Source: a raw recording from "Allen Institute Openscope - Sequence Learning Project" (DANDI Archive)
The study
Head-fixed mice on a running wheel passively watch three 2 s greyscale natural movie clips (A, B, C) while two-photon microscopy images four visual cortical areas at two depths each. Random-order sessions with clips and grey screen come before and after training on the fixed sequence A-B-C, to ask whether cortical neurons come to predict a learned sequence and whether this is common to several areas.

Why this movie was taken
It is one excerpt of many, not chosen for its content, from a random-order session with 2 earlier training sessions on record. Awake female mouse 677038, 106 days old, Cux2-CreERT2;Camk2a-tTA;Ai93(TITL-GCaMP6f); primary visual cortex, 175 µm deep, 7 min into the session. GCaMP6f in upper-layer excitatory neurons brightens when a cell fires. Left: fluorescence. Right: same field as dF/F against each pixel's clip median, black 0% to white +25%; decreases are not shown and flickering speckle is noise. 142 frames, about 0.42 s apart, 0 to 59.26 s; 4 raw frames averaged, smoothed, motion-corrected; 1.2 µm pixels. Onsets (s): B -1.3, 0.7, 4.7, 6.7, 12.8, 14.8, 16.8, 22.8, 30.8, 46.8, 48.8, 56.8; A 10.8, 20.8, 28.8, 34.8, 40.8, 42.8, 50.8, 52.8, 54.8; C 24.8, 26.8, 36.8, 38.8, 44.8; grey 2.7, 8.7, 18.8, 32.8, 58.8. Recorded running speed is 0 cm/s throughout.

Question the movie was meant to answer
Does fluorescence change anywhere in this V1 field during the clips and grey screens, where and when, and is any change related to stimulus identity or order?

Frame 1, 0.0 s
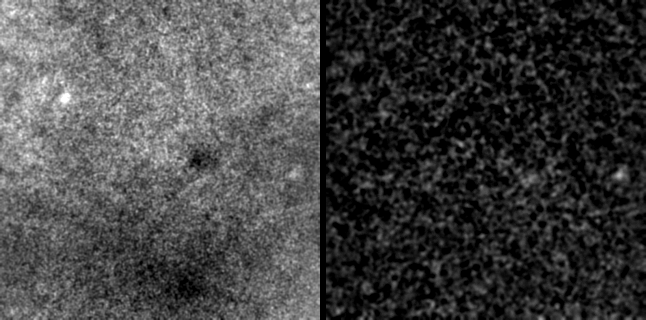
The system is a sheet of upper-layer excitatory neurons in primary visual cortex. They receive visual drive relayed through thalamus and layer 4, along with input from neighbouring and higher cortical areas. When one of these neurons fires, calcium enters through voltage-gated channels and binds GCaMP6f, so its soma brightens within a fraction of a second and fades over roughly a second. In other V1 recordings, natural movies drive sparse firing, with each cell preferring particular features and moments. With A, B and C in random order and the mouse stationary, the test is whether any cell follows clip identity, the preceding clip or grey screen, or neither.

About 1.3 s into a B clip, most of the population shows no resolvable activity. One soma-sized spot near the field's right edge is above its own median and coincides with a faintly bright body, so it is probably a neuron with raised calcium. A weaker rise just below the dark central gap also stands out from its surroundings, so it may be a second neuron, though neuropil or noise is not excluded. The brightest body, on the left, shows no matching rise, so it probably has high resting fluorescence rather than a current burst. The dark gap is probably a blood vessel, which excludes the indicator. One frame cannot tie the active spots to B.

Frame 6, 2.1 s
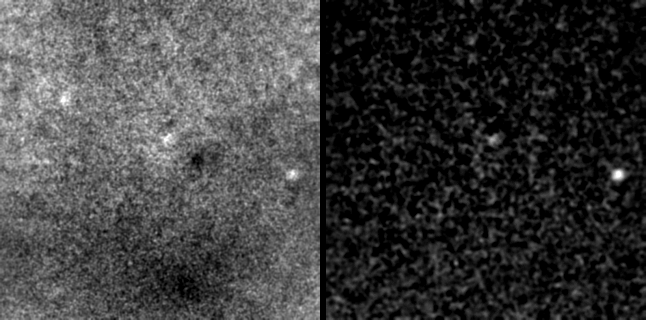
The neuron near the right edge has fired again. Its soma was back at background by 0.4 s and stayed there through 1.7 s, then stood out sharply by 2.1 s in both raw fluorescence and dF/F. A rise within one sampling step fits a short spike burst loading GCaMP6f. This is about 1.4 s into the second B clip, and the weaker signal at 0.0 s came about 1.3 s into the first, so the cell may prefer a feature late in B. Two presentations are suggestive only, and spontaneous firing remains possible.

A second, dimmer cell just above and left of the dark gap also becomes active at 2.1 s. It showed no clear rise at the matching time in the previous B, so its response is unreliable or unrelated.

Signal across the whole field dipped at 0.4 to 0.8 s and recovered by 1.3 s. The tissue stays steady sideways, so stray screen light, shared neuropil activity or slight axial movement are the remaining explanations. The cell below the gap shows no rise at 2.1 s.

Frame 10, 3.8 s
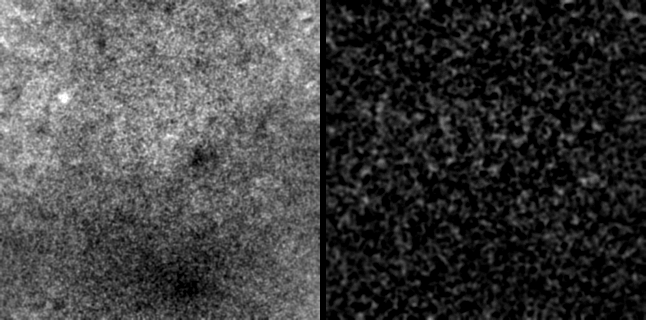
Both active neurons stop firing and clear their calcium as B gives way to the grey screen. The cell near the right edge has already dimmed sharply at 2.5 s, about 0.2 s before grey onset, while the cell beside the dark gap is still near its peak. By 2.9 s neither stands out in dF/F, and both stay quiet through 3.8 s. The right-hand cell's brief burst therefore ended during B, and grey did not switch it off. Its fast fade fits calcium extrusion and GCaMP6f unbinding after a few spikes. No cell shows a resolvable response to grey onset.

The whole field dipped again at 2.5 s, about 1.8 s into B; the earlier dip began about 1.7 s into the previous B. That match could reflect shared neuropil activity or screen light reaching the detector, though movement remains possible. The weak, grainy rise across the field at 3.8 s marks no individual cell, so it is not evidence of firing.

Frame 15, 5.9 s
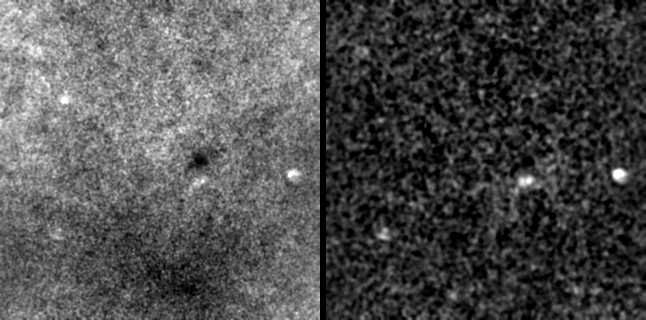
At least three upper-layer neurons fire during this third B, after no strong cellular activity through the rest of grey. The right-edge neuron is silent at 5.0 s, bright at 5.5 s (about 0.8 s into B) and brighter still at 5.9 s, so it has now been active in all three B clips. Its onset is earlier than in the previous B, when it was still quiet about 1.0 s in, so its timing varies. A neuron in the lower left is strongest at 5.5 s and already fading as the cell below the dark gap lights up at 5.9 s. This order could reflect different preferred moments in the clip. The lower-left neuron showed nothing at the matching moment of the previous B, so it does not answer every presentation.

The gap cell is active about 1.2 s into B, close to its moment at 0.0 s in the first B, but it missed the second. The left bright body rises only weakly at 5.5 s.

The field stays near its usual level through late grey and into B, with no dip at the change from grey, then brightens about 0.8 s into B. The repeated firing supports a visual response to B, but A and C are still untested.

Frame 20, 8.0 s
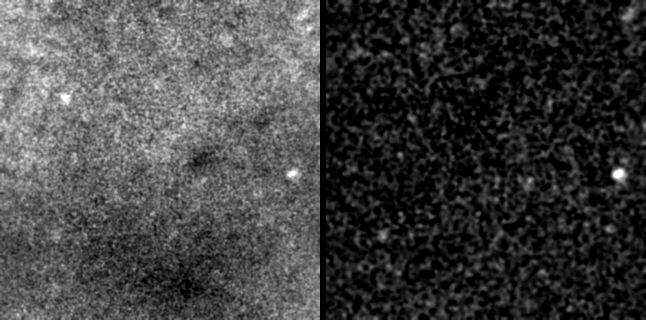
The upper-layer neurons now repeat much of their pattern in a second, back-to-back B clip. The right-edge neuron stays bright through 6.3 s, loses most of its signal by 6.7 s as the clips change over, is nearly silent at 7.1 s, then rises at 7.6 s and is strong at 8.0 s, about 0.9 and 1.3 s into B. The lower-left neuron peaks at 7.6 s and fades by 8.0 s, matching its timing in the previous B. That B followed grey and this one followed B, so the repeat favours clip content as the drive over the preceding stimulus.

The gap cell had dimmed by 6.3 s and shows only a faint rise at 8.0 s, so its response is less reliable.

The whole field dipped again at 6.7 s, which exaggerates the fade in dF/F, but the right-edge soma also nearly vanishes in raw fluorescence while the left bright body remains. The field has now dipped as each of the three B clips ended, and not at the change from grey to B, so the dip goes with the end of B; its cause is unresolved. Selectivity for B still awaits A and C.

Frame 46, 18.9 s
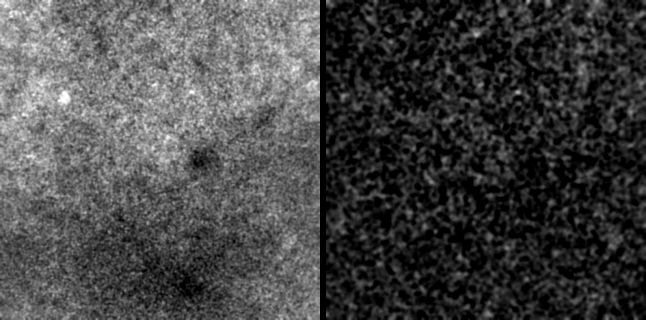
The B-responsive neurons keep following B, then weaken together when it is shown three times running. The right-edge neuron clears its calcium within about half a second of grey onset and is silent through grey and a full A clip. It is strongly loaded from about 0.65 s into the next B and from 0.75 s into the one after, but only faint throughout the third. The lower-left neuron does the same, firing sharply about 0.65 and 0.75 s into the first two and only weakly in the third. Adaptation to the repeat or a shared drop in responsiveness could explain this; one run cannot separate them.

A neuron just below the left bright body fires through most of the first of these B clips, fades early in the second and does not fire again. Two further neurons, at the upper left and upper right, burst briefly at 13.4 s, so this B after A engages at least five cells. Another at the right margin is active at the 16.8 s changeover, probably from late-B firing.

During A, a different neuron, above and right of the left bright body, rises modestly about 1 s in. The right-edge and lower-left neurons therefore favour B over the one A sampled here. The whole field also dims mid-to-late in A, so these dips are not confined to clip changes.

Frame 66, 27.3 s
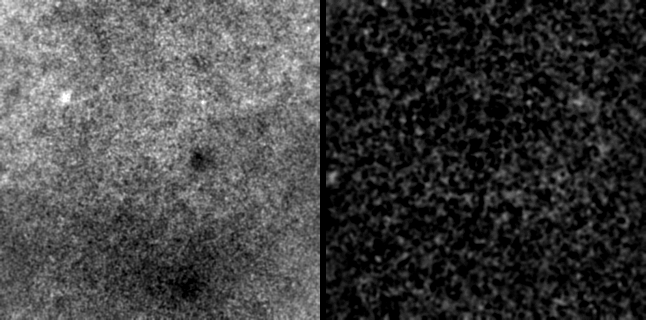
Two neurons fire together during grey, with no clip on screen. A cell left of the dark gap and another just above it are both bright by 19.8 s, about 1 s into grey; the first fades by 20.6 s, while the second brightens again then and is still loaded as A begins. This is spontaneous or internally driven activity, or a delayed response to the change to grey.

In A, the neuron above and right of the left bright body again rises modestly about 1.1 s in, as in the previous A. In B, the lower-left neuron fires sharply at 0.7 s and has nearly cleared by 1.6 s, just when the right-edge neuron becomes strongly loaded. Both are silent in A and in the first C, so they probably prefer content in B.

The neuron just below the left bright body also fires late in this B and decays into C. Its earlier response was likewise in a B preceded by A, and it was not evident in B clips after grey or another B. An effect of the trained A-to-B order is possible, but two events could also be unreliable B responses.

A neuron near the bottom left corner is weakly loaded as the first C gives way to the second. The field dims again late in A and late in C; the repeat in A hints at a clip-locked cause, neural or optical.

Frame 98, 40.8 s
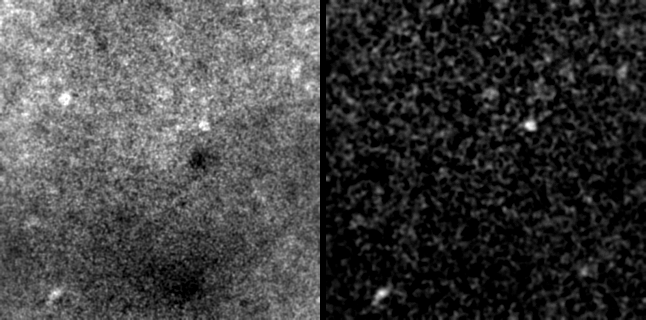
Separate groups of upper-layer neurons now follow A, B and C. In both A clips, a neuron at the bottom left corner and one near the top fire about 1.3 to 1.5 s in, at 30.3 and more strongly at 36.1 s. The cell above and right of the left bright body fires strongly 0.9 s into the second A only. One A followed C and the other grey, so clip content is the likelier drive.

The two B neurons come apart. The lower-left one fires at full strength at 31.5 s, 0.7 s into B, while the right-edge one stays silent throughout. A field-wide loss of focus or responsiveness would have spared neither, so the miss belongs to that cell or its inputs.

The neuron just below the left bright body now fires at the start of A after C, and not in the A-preceded B that follows. This weakens the idea that it signals the A-to-B order.

Late in C, a neuron at the top margin fires 1.4 s into two of the C clips. Another bottom-corner neuron, about 30 µm from the A cell, is weak at 38.7 s and strong at 40.8 s, as its clips end. A cell just above the dark gap is bright from 1.5 s into the last C. The field dims mid-to-late in both A clips, supporting a clip-locked cause.

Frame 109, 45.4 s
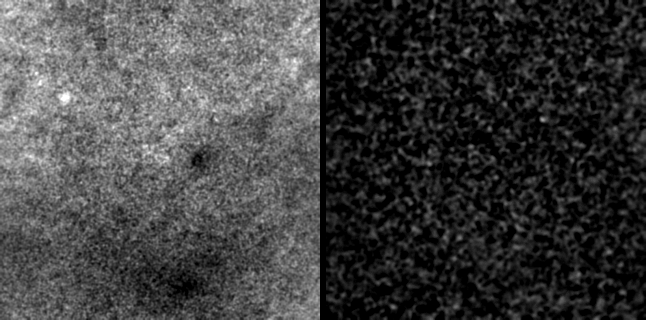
The late-C neurons clear their calcium once A begins, and A-responsive neurons take over. By 41.6 s, 0.8 s into A, the bottom-corner C neuron and the cell above the gap are back near background, supporting firing late in C over a response sustained by A. The gap cell shows only a small second rise near the change to the next A.

The cell above and right of the left bright body fires about 1.2 s into the first A. The bottom-corner A neuron is weak in the first A and strong 1.3 s into the second, joined there by the neuron near the top. One A followed C and the next followed A, so these responses do not need a particular preceding clip.

Two different neurons below and left of the left bright body also fire. The nearer one is strongly active 1.6 s into the first A, nearly gone by 42.9 s, then active again 1.3 s into the second, so it repeats here. A neighbour farther left is bright at 42.9 s, just 0.1 s after the second A begins, so it probably fired late in the first A; it does not repeat by 45.4 s.

No cell stands out 0.6 s into the next C, too early to test the late-C preference. The field dims mid-to-late in both As and recovers near the clip changes, strengthening the clip-locked pattern.

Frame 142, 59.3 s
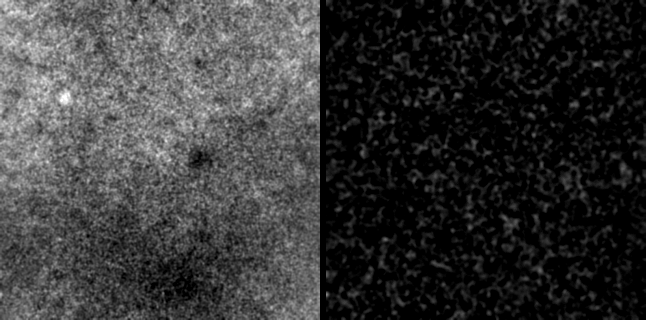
The B neurons falter through two B clips, the A neurons fire through three A clips, and the B neurons then return. In the B clips at 46.8 and 48.8 s the right-edge neuron is silent; the lower-left neuron misses the first and is weak in the second. A neuron high on the right fires strongly late in the second.

A small group then follows A. The cell above and right of the left bright body is at most weak in the first A, then clear about 1.0 s into the second and 0.7 s into the third. The bottom-corner A neuron, distinct from the late-C corner cell, is loaded by 1.1 to 1.4 s in all three, less in the later two. In the first two it is joined by a lower-left and a right-side neuron. These As followed B, A and A, so clip content is the likelier drive; the decline could be adaptation. These somata stand out although the field dims in each A.

In the B that follows A, the lower-left neuron fires strongly and the right-edge neuron clearly, both by 0.8 s. At 1.6 s another neuron is strongly active, about 45 µm from the cell just below the left bright body; it also fired early in the B at 46.8 s. The below-bright cell itself is silent, so this A-to-B transition gives it no order signal. By 0.5 s into grey no soma stands out.

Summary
Upper-layer V1 excitatory neurons receive visual drive and recurrent input. Brief spike bursts load GCaMP6f with calcium, so a few somata brighten and then clear, most within about a second, while most of the population stays below detection. Silence here does not mean no spikes: in this mouse line isolated spikes are often missed under population imaging (PMC8060029). Two neurons follow B. The lower-left one fires briefly about 0.7 s into the clip, strongly in seven of the eleven B clips sampled then. The right-edge one fires longer and usually peaks later, strongly in seven of twelve. A separate group follows A, about 0.7 to 1.5 s in. Fewer cells fire late in C, and two fire together in one grey period. Others fire once or without clear preference. The mouse stays stationary, so running does not explain the variation.

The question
Largely yes for identity, no for order. Fluorescence rises in single somata. The two B neurons show no clear event in A or C, or in grey beyond the decay of B responses. A bottom-corner neuron fires clearly in six of nine A clips, weakly in the rest, and never clearly outside A; the cell above and right of the left bright body and one near the top behave similarly. Shuffling the clip labels seldom reproduces this locking (p about 0.003 to 0.04 per cell, uncorrected for choosing the cells). Late-C tuning is weaker: a top-margin cell fires in two of five C clips, and a second corner cell, about 30 µm from the A cell, is clear once and weak at other C ends. Grey onset evokes no consistent response. The tuned cells respond after several different predecessors: B cells after grey, A and B; the corner A cell after grey, A, B and C. The cell just below the left bright body fires in only two of four A-preceded B clips and once in an A after C, so it gives no evidence for order. A single excerpt cannot test learning.

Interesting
1. The two B neurons fail partly together and partly apart. Both weaken in the third consecutive B and falter at 46.8 and 48.8 s, which suggests adaptation or shared state. Yet at 31.5 s the lower-left neuron fires fully while the right-edge one is silent, and in the B at 0.7 s the reverse holds, so one global change cannot explain every miss. Other V1 work describes well-timed but stochastic firing episodes in natural movies (PMC8397750). Compare with pupil size and eye position across many repeats.

2. The right-edge response is present by 0.65 to 0.9 s in five B clips but only by about 1.4 to 1.6 s in those at 0.7 and 22.8 s. Two effective features in B, with the early one sometimes failing, could explain this. Confidence is moderate to low; play the clip segments separately and map the receptive field.

3. The whole field brightens about 0.7 s into B, dims as B ends and dims mid-to-late in A. Much the same time course appears in recordings from other mice and areas, and it adds nearly the same amount to dim and bright tissue here. Stray screen light is therefore likelier than neuropil activity, though shared visual drive is not excluded. Record with the laser off to decide.

